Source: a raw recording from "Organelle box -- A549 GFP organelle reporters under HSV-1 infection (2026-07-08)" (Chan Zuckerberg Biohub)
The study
Live human A549 lung adenocarcinoma cells, each well carrying one GFP-tagged organelle marker, are left uninfected or infected with mCherry-tagged herpes simplex virus 1 at MOI 3, and imaged every 3 h on a spinning-disk confocal. The collection pairs organelle reporters with label-free phase, a nuclear stain and a virus signal.

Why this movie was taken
It is one field of an uninfected control, well D2; 18 control fields (wells A2, D2) and 32 infected fields (B2, C2) were filmed with this marker. Nobody chose it for what it shows, and it may be uneventful. Top left: GFP-TOMM20 (mitochondrial outer membrane), a maximum projection that may not span the cells' whole depth. Top right: phase, one plane. Bottom left: virus mCherry channel, one plane. Bottom right: Hoechst (DNA), one plane. Seven frames at 0, 3, 6, 9, 12, 15 and 18 h after virus was added to the infected wells; 0.351 µm per pixel. Fluorescence has gamma 0.7 and fixed contrast, and the brightest parts can saturate. Bleaching, drift and focus are uncorrected. Cells can move, divide or detach unseen between frames.

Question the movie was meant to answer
Without virus, what do the mitochondrial marker, cell outlines and nuclei look like over 18 h, and does anything change?

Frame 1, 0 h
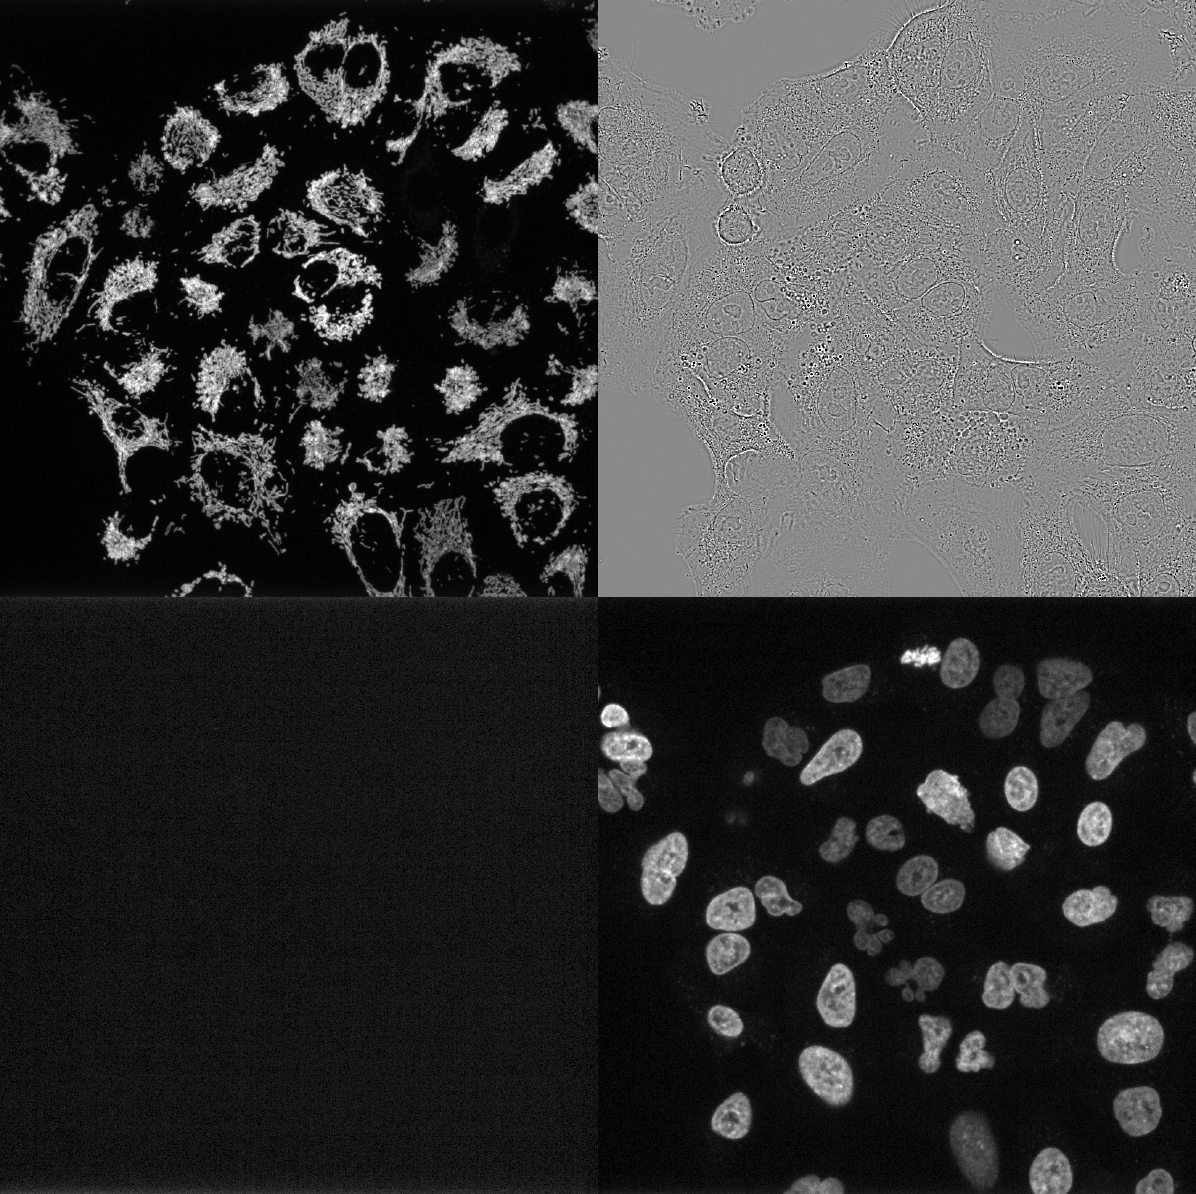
A549 cells, a human lung adenocarcinoma line with alveolar type II-like features, grow here as a spreading epithelial patch with bare substrate still beside it. TOMM20 is a receptor of the outer-membrane import complex, so the GFP fusion outlines mitochondria, which normally move along microtubules and continually fuse and divide. HSV-1 is known from other work to remodel this network. This uninfected field asks what growth, division and repeated imaging do by themselves.

At 0 h most cells hold short rods and tubules packed around or to one side of the nucleus, while a few flatter cells spread longer filaments outward. Reporter level varies between cells; two nucleated cells are almost unlabelled, probably reflecting uneven expression rather than missing mitochondria. The virus channel shows no cell-shaped signal, as expected.

The population is cycling: near the patch's upper edge, one cell has compacted its chromosomes into a bright, ragged bar, consistent with a metaphase plate seen edge-on, with mitochondria surrounding it. Two neighbouring rounded cells may be recent daughters or loosely attached cells; their DNA is too faint in this plane to tell. Several interphase nuclei are already deeply lobed, so irregular nuclei here cannot be a viral effect. Some cells also contain clustered refractile granules, possibly lipid droplets or lamellar bodies.

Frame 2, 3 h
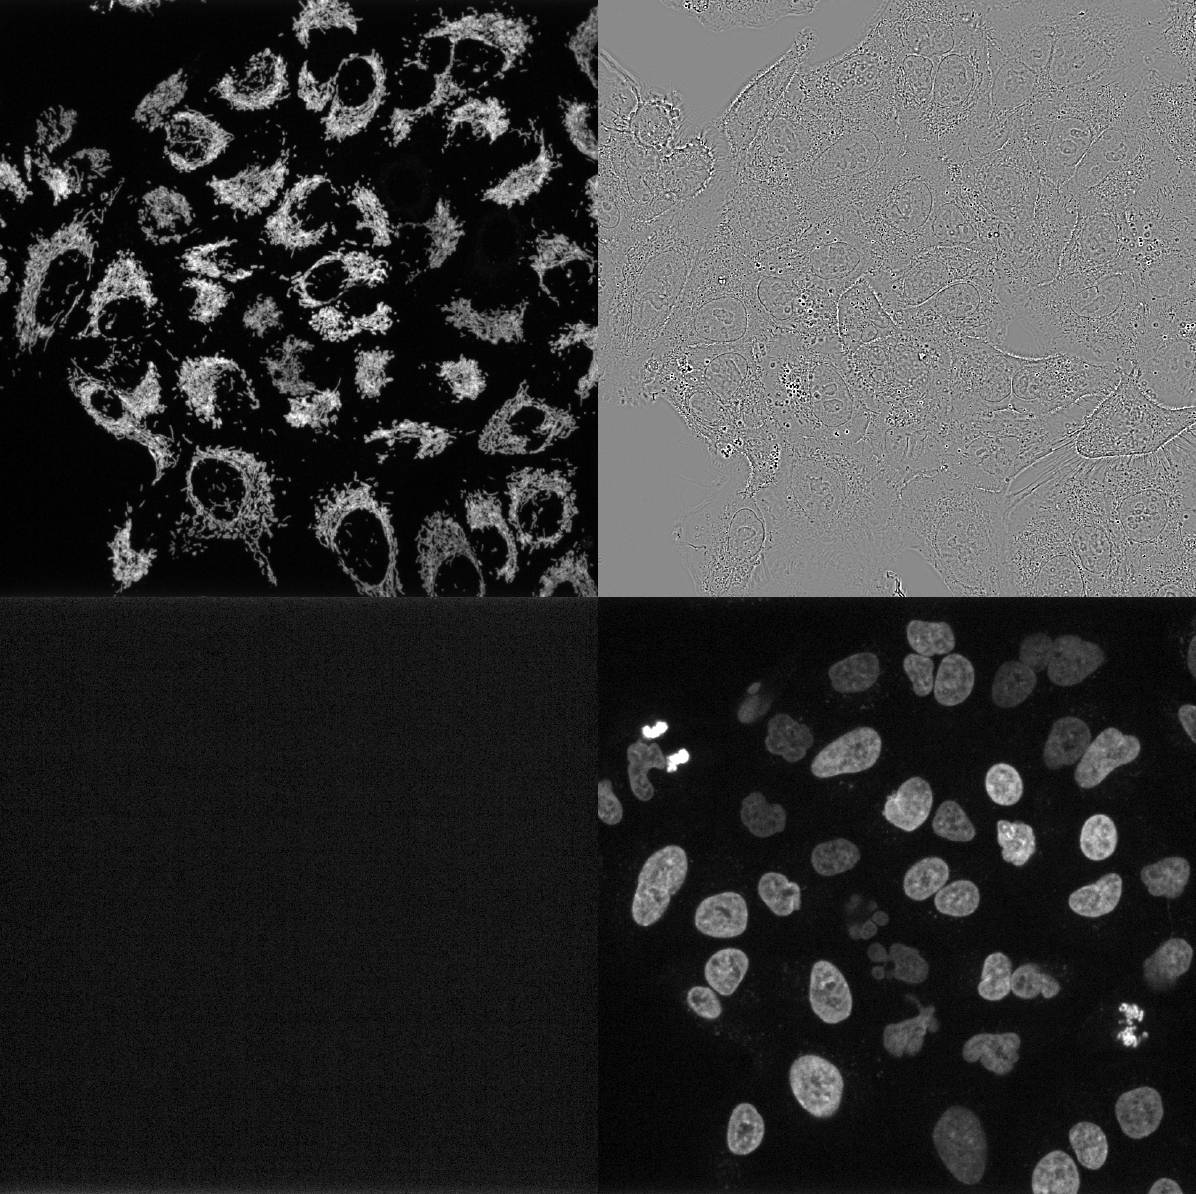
Cell division continues in the uninfected patch. The metaphase cell near the upper edge has probably completed mitosis: its plate is gone and two close interphase nuclei, each with mitochondria beside it, occupy its place. Two more cells are now dividing. At the left edge, paired compact chromatin masses indicate late anaphase or telophase, with mitochondria distributed around both. On the lower right, a large interphase nucleus has become ragged condensed clumps, probably prometaphase. This cell has drawn in its body and left retraction fibres, while its mitochondria remain a tubular ring around the chromosomes.

The two formerly rounded cells appear to have spread and separated, with nuclei now detectable, which favours recent daughters without proving it. Neighbouring cells have extended over much of the bare gap on the right. The multilobed nuclei persist, so that shape does not by itself signal imminent death. Interphase cells keep rods and tubules despite repositioning around their nuclei; there is no population-wide mitochondrial fragmentation, and the virus channel stays empty.

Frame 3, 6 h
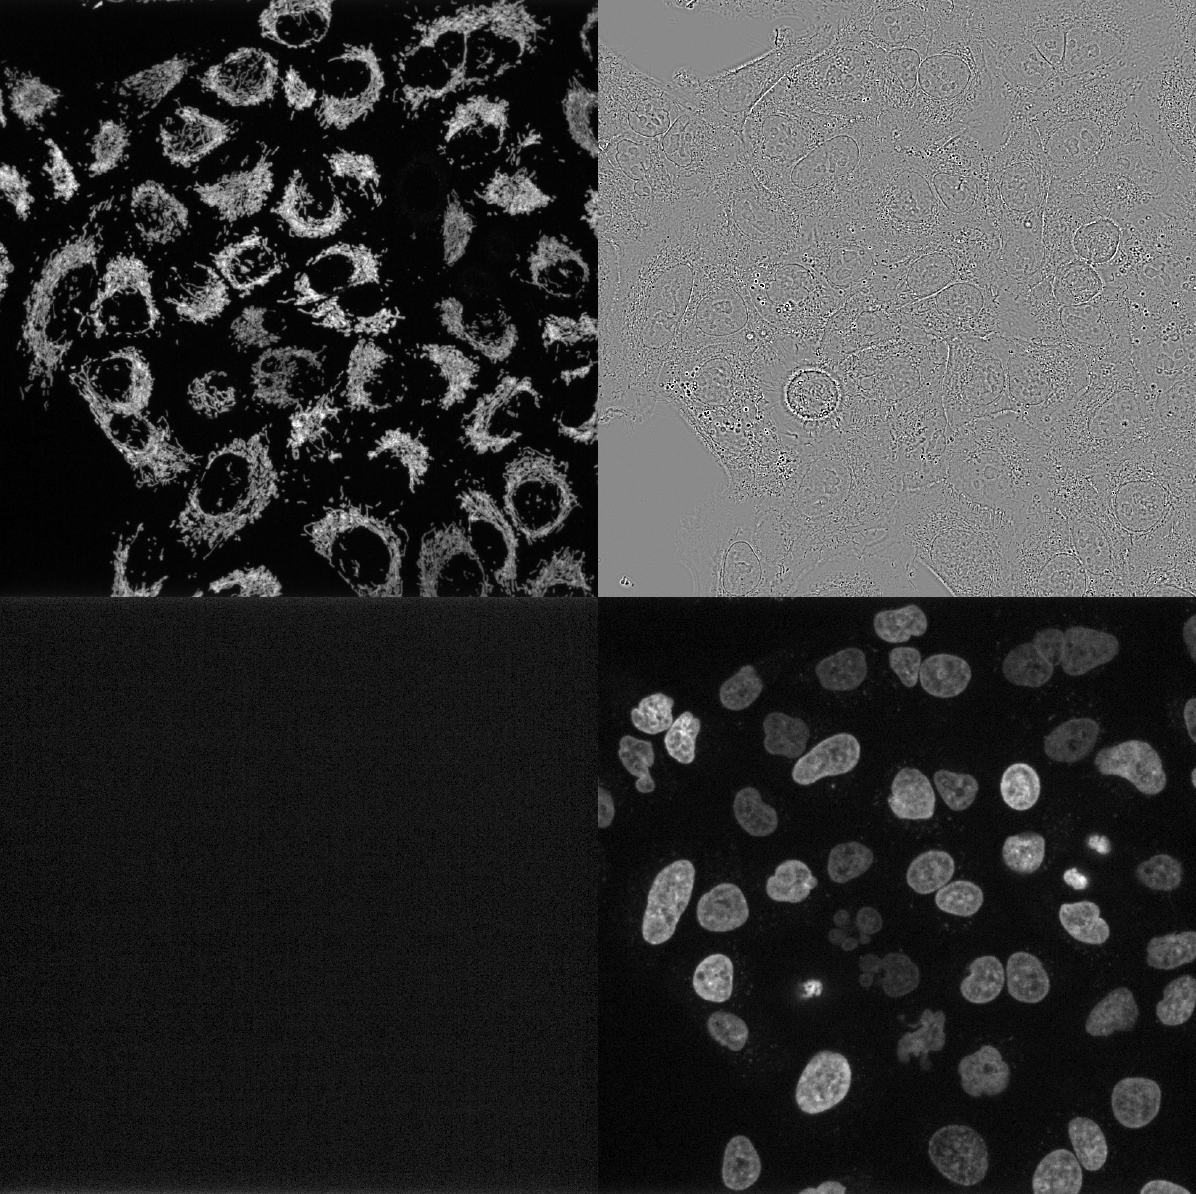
The uninfected cells keep moving through mitosis, and two divisions under way at 3 h have probably finished. At the left edge, the separating chromatin masses have decondensed into two textured nuclei in flattened daughters. On the lower right, two interphase nuclei replace the condensed clumps, each with mitochondria beside it.

Two more cells have entered division. One of the almost unlabelled cells is now a pair of touching round cells, each with compact chromatin, consistent with telophase. Neither shows appreciable TOMM20 signal, so the daughters apparently inherited the low-expressing state. In the lower left-centre, a cell with an oval interphase nucleus at 3 h has rounded up. Its condensed DNA is only partly caught in this plane, so the stage is unclear, but its mitochondria remain short, curved tubules, favouring mitosis over death.

Some irregular nuclei have become rounder while the multilobed ones persist. Interphase mitochondrial networks reposition without a shared change in form, and the virus channel remains empty.

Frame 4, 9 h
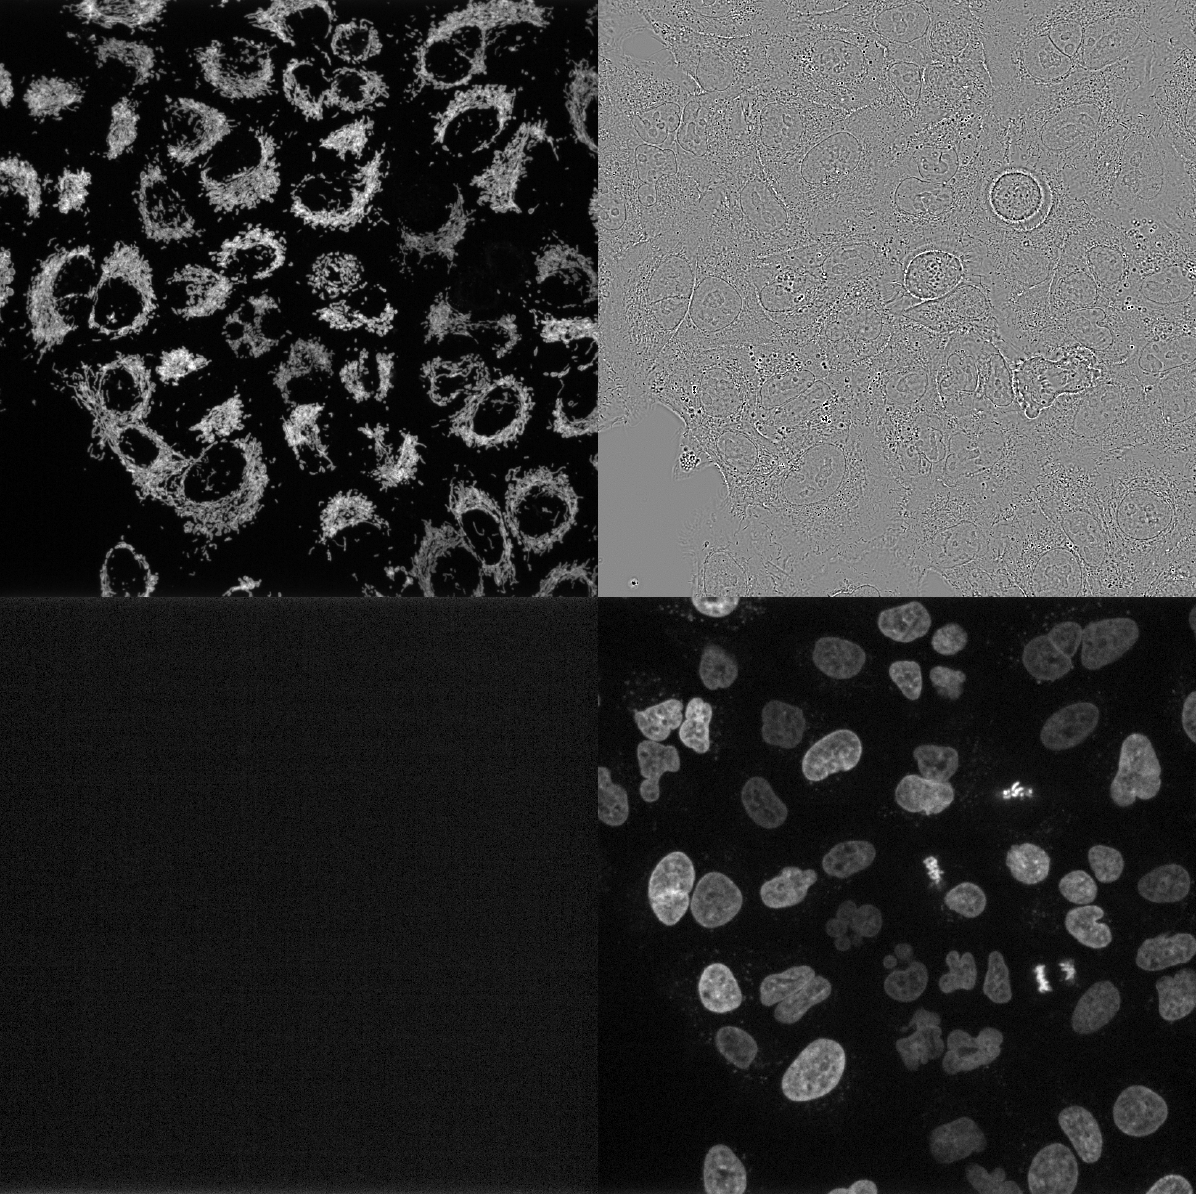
Division now touches several parts of the uninfected patch, and three cells are caught with fully condensed chromosomes. The second almost unlabelled cell has rounded up, with its chromosomes in a probable metaphase plate. A labelled cell near the centre also carries a plate, and its mitochondria have changed from an interphase crescent to short, scattered pieces. Mitotic fission, in other work driven by CDK1 acting on DRP1, would explain this. To its lower right, two parallel chromatin plates separate in an elongating cell, marking anaphase; its mitochondria are still long tubules around both plates, so the degree of mitotic fragmentation differs between cells.

The 6 h cell of uncertain stage was indeed dividing: two adjoining nuclei replace it, with mitochondria massed on opposite sides. At least three further mitoses probably fell between frames. Near the top, two small nuclei replace a large one. Beside the anaphase cell, its neighbour's nucleus has become two, each with nearly half the earlier Hoechst signal and its own mitochondrial bar. Near the lower edge, a very large, dim nucleus has given way to two smaller ones. The low-expressing daughters stay nearly unlabelled.

In one multilobed cell, mitochondria now thread between the lobes. Cells have covered most of the upper-left gap. Interphase mitochondria remain rods and tubules, and the virus channel is empty.

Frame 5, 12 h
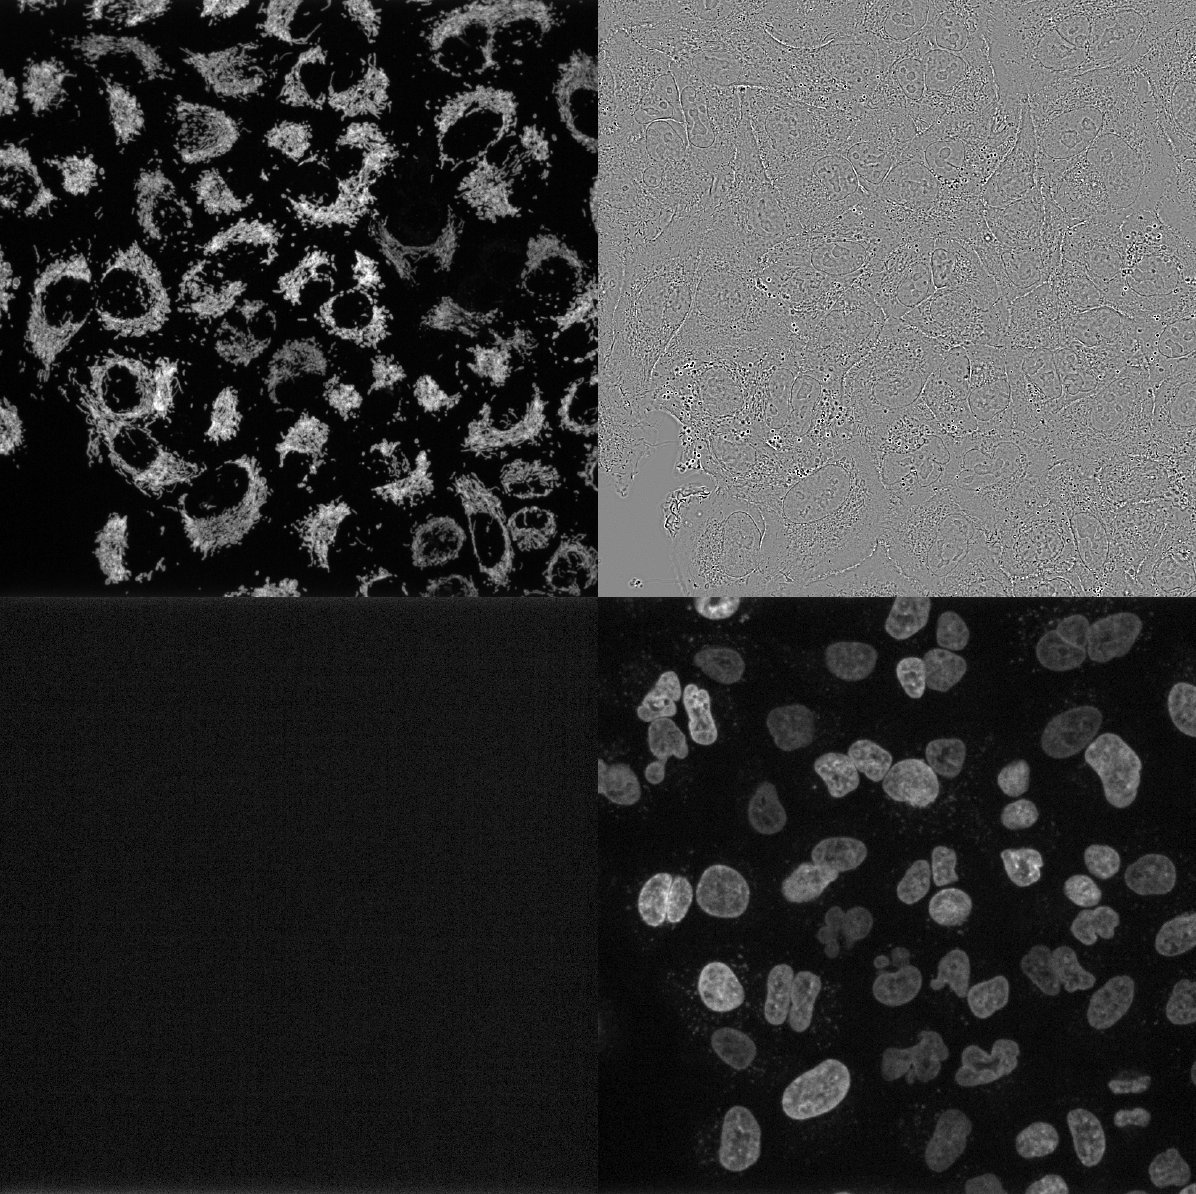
All three cells with condensed chromosomes at 9 h have left mitosis within 3 h, so chromosome segregation is proceeding without obvious arrest. Where the almost unlabelled metaphase cell stood there are now two small nuclei, still with little TOMM20 signal around them. The central metaphase cell and the anaphase cell are each replaced by two neighbouring nuclei. Their mitochondria are gathered in dense clusters on opposite sides, and the central cell's scattered pieces have become packed rods and tubules again. That fits fission being reversed after mitosis, as fusion resumes and microtubules rebuild.

A large interphase cell at the lower right has gone to late telophase in one interval: two flattened, still compact nuclei lie parallel, each within its own mitochondrial cluster. Two more divisions were probably missed between frames. In the upper centre, a pair of smaller nuclei replaces one large nucleus; at the lower edge, beside an unchanged elongated cell, one large nucleus has become two smaller ones in cells that share the mother's dim TOMM20 level.

Lobed nuclei and their small satellites persist. Cells have closed much of the lower-left gap, with a ruffled edge there, while interphase mitochondria stay tubular and the virus channel stays empty.

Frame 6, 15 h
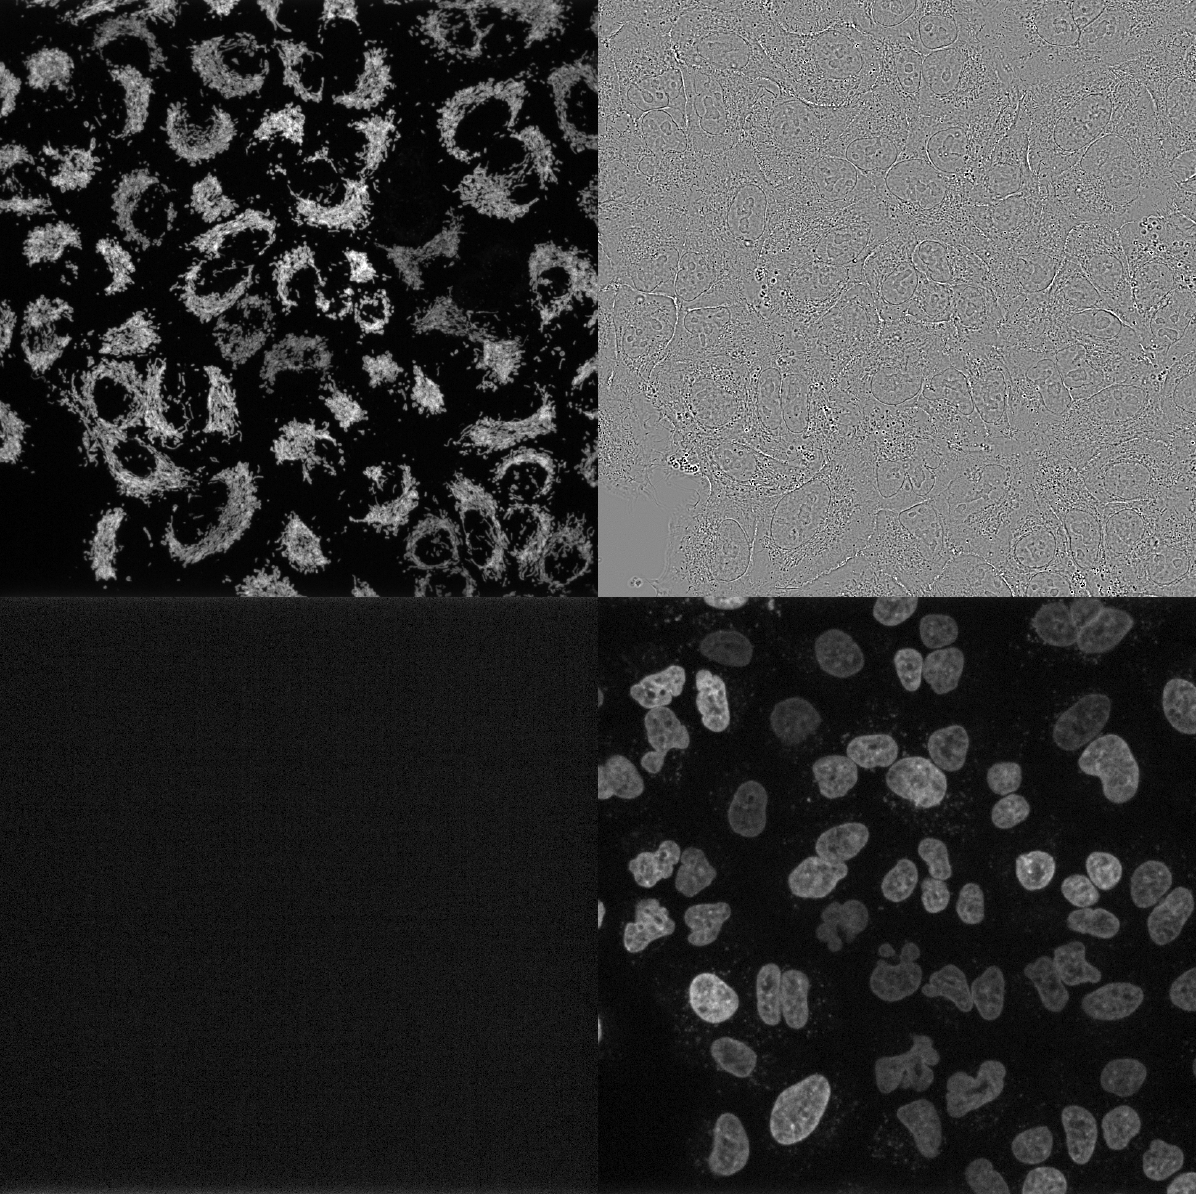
Between frames, three more uninfected cells have probably divided, all of them going from one interphase state to the next within 3 h. On the left, four smaller nuclei, each with its own mitochondrial cluster, replace two neighbouring cells. One of those cells had a deeply cleft nucleus, or possibly two touching nuclei. The two outer newcomers are knobbly and the two inner ones smoother, so the likely mother with the cleft nucleus passed an irregular shape to both daughters; lobing did not prevent division. Near the centre, one round nucleus has become two, and its mitochondrial ring has split into smaller groups of short pieces.

The telophase pair at the lower right now has rounded interphase nuclei and more open mitochondrial networks. Beside the lower-left gap, two adjacent, elongated sister nuclei have mitochondria drawn out from dense clusters into longer tubules, fitting continued post-mitotic fusion and cell spreading.

Cells have also advanced into the gap. No nucleus shows clear mitotic condensation now, and the virus channel stays empty.

